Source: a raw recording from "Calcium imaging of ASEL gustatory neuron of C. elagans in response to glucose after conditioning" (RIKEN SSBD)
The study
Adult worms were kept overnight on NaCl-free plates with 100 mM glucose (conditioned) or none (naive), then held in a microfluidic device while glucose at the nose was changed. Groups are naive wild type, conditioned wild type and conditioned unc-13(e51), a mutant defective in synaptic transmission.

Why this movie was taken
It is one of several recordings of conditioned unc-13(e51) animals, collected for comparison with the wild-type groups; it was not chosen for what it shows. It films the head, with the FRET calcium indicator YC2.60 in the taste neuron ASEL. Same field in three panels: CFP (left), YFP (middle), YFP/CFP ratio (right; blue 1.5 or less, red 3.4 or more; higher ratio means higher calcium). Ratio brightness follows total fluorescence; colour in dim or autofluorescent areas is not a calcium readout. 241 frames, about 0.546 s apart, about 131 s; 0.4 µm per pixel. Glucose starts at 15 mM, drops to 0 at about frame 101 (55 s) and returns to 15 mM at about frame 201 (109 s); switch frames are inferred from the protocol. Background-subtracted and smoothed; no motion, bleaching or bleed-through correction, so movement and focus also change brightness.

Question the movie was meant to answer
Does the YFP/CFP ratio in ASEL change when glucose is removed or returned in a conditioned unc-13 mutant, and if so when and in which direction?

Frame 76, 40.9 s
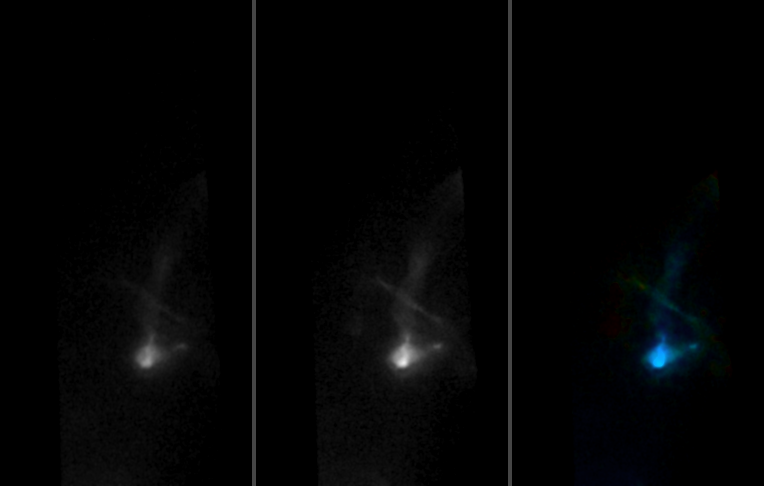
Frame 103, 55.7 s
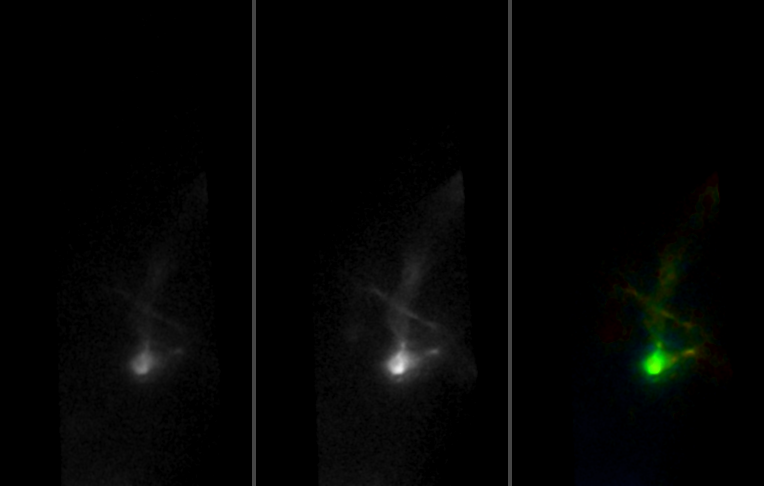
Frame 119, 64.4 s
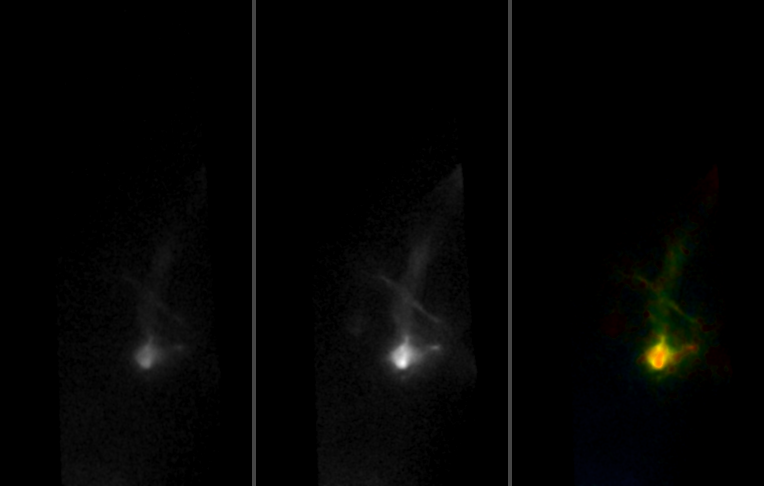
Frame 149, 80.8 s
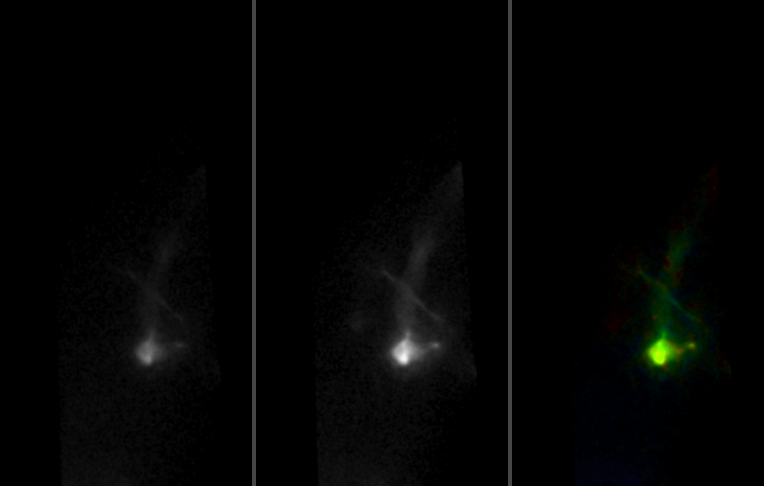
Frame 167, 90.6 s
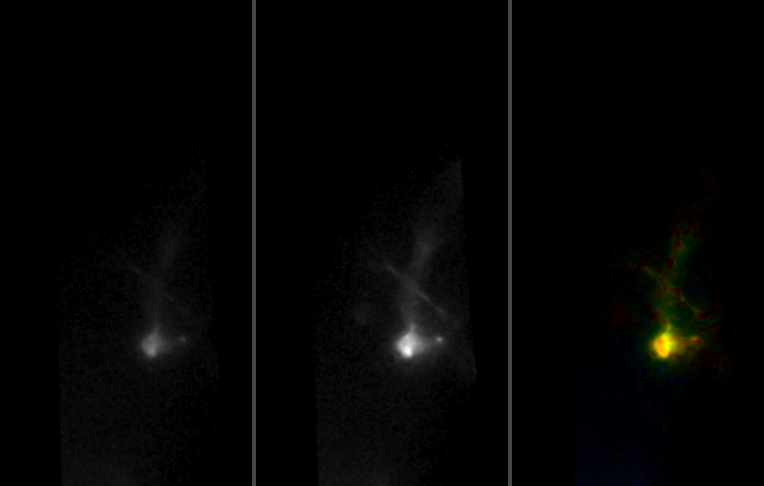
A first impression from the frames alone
The axon appears to reset fully in the trough near 71 s while the soma still looks active. Frames: at 67.1 s, and more so at 71.0 s, the nerve-ring axon is at the low end of the ratio scale, at or below its look before removal, and the dendrite is nearly so. The soma still reads about 2.3. The same pairing of a low axon with a soma near 2.3 recurs at 115.7 to 117.4 s after glucose return. Inference: the soma, with its larger volume, may lag behind cell-wide activity. Excitation could then have stopped almost completely near 71 s with glucose absent, so the raised somatic trough is not good proof of a continuous drive. Axonal output could be episodic while the soma looks tonic. The fibre is dim and lies in haze.

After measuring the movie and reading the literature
Taste neuron's axon calcium recovers before its body
In one lull in one animal, while glucose was absent, calcium in a worm taste neuron's axon fell back to its pre-stimulus level while the cell body still read high, probably because the body clears its signal more slowly and because the axon was already raised beforehand.

Not tested, and not testable here: membrane potential, transmitter release, or an axon-targeted indicator. A lag model from axon to soma came out against simple lag as the full account (trough misfit 0.20-0.25). The trough is one event, in 1 of 4 conditioned unc-13 animals.

The source paper measures ASEL's cell body only, so a raised body is easily read as continuing activity. In this animal there is a lull about 15 s after removal, with glucose still absent. I recovered CFP and YFP by inverting the display gamma, registered the head and measured the nerve-ring fibre with background beside it.

The observation holds for the axon. At 70-71 s the soma reads 2.30-2.35 against 1.90 before removal; the two fibre segments read 2.03-2.13 and 1.81-1.93 against 2.54 and 2.21. 'At' its earlier level is firm; 'below' depends on the window, and the corrected left trace can be biased by 0.36. The dendrite does not reset.

The interpretation is partly right. The soma falls in the lull at 0.108 ± 0.006 per s and after glucose return, at matched level, at 0.095 ± 0.006. I infer that drive fell near its glucose-present level, then restarted. The soma also decays more slowly at the end: 9.7 s against 5.0-5.4 s. In the lull itself one fibre segment led the soma at half-fall and one trailed. A raised trough soma is therefore poor proof of continuous drive, as the first reader warned.

'Reset fully' is relative. At matched soma the raw axon was already high before removal, 2.49 and 2.14, against 1.66 and 1.59 at the end. The corrected right segment shows a smaller gap (2.52 to 2.24), and that segment had dimmed by a third.

Elsewhere, low axon with raised soma after glucose return appears in 2 of 3 other conditioned unc-13 movies, one weakly. The axon excess before removal is found in 3 of 3 animals with a matched comparison; the fourth is unresolved, and the single naive animal gives mixed bins. No conditioned wild-type axon was visible.

Could processing produce it? I used the CFP and YFP panels, smoothed by 0.9 px, not the 2.5 px ratio. Eight-bit depth, clipping at zero and widefield haze weaken the fibre values; rising haze ratio in the trough acts the other way.

ASER was already shown to have a faster axon than soma (PMC5224993). This is a new case of that kind; the pre-removal axon excess is what remains open. Decisive: an axon-tethered indicator in naive and conditioned animals of both genotypes, with a long recording after return.

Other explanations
Compartment gain or indicator nonlinearity without drive stopping (about 20%). For: one mapping (axon = about 1.45 x soma - 1.3, tau 0.75 s), fitted while glucose is absent, predicts the trough within 0.14 and fits frames 213-218. Against: matched decay rates.
Haze or background artefact (about 12%). For: dim fibre, left injection bias of 0.36; corrected values at matched soma 2.3-2.6 disagree between trough and final fall (left 2.17 vs 1.87, right 2.33 vs 2.85), although raw values agree (2.28 vs 2.23, 2.09 vs 2.12). Against: right injection accurate, haze ratio rises in the trough.
Focus, motion or bleaching (about 5% for the trough). Against: a check, pose correlation up to 0.22, soma YFP 0.549 at start and 0.544 at end. For the before/end comparison it is more serious: the right fibre dims by about a third by the end.
Fibre not ASEL's axon (about 3%): it follows the soma (r 0.96-0.98); identity is inferred.

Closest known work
Nearest: PMC5224993 (opened). ASER dendrite, soma and axon calcium on NaCl downstep. Same: axon peaks and decays faster than soma, with soma volume offered as a reason. Differs: ASER, NaCl, G-GECO, averaged normalised traces. Left as new: ASEL, glucose, a lull during the stimulus, and a possible axon excess before it.
PMC10503759 (opened): source paper, cell body only.
PMC6401061 (opened): ASEL all-or-none depolarisation, EGL-19 in dendrite, soma and axon; calcium imaged in somata and cilia.
PMC9142520 (opened): basal release from the ASER axon, not its calcium.
PMC6664352 (not opened): review of calcium signals by compartment.

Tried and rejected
Small lag alone (tau 0.75-2.75 s): fits from removal on only with a free gain, leaving the pre-removal axon about 0.6-0.95 too high. Unit-gain lag: rms 0.21-0.32. One- and two-time-constant lag over the whole movie: two-constant fit misses the trough by 0.20-0.25; one-constant fits the trough but misses pre and end by about 0.3. In UNC13_4 (to frame 206) R2 is 0.79-0.83. Pose: no correlation. UNC13_4 matched bins conflict: soma 2.2-2.5 axon 3.00 pre vs 2.58 glucose-free; soma 2.0-2.2 2.50 vs 2.71 (4 frames). Naive decay fits: one failed to converge; the other gave soma tau 5.0 ± 0.7, axon 2.7 ± 1.1 s. UNC13_6 stub at peak (up to 9.5) and its last frames, where tracking slipped: not used as evidence.

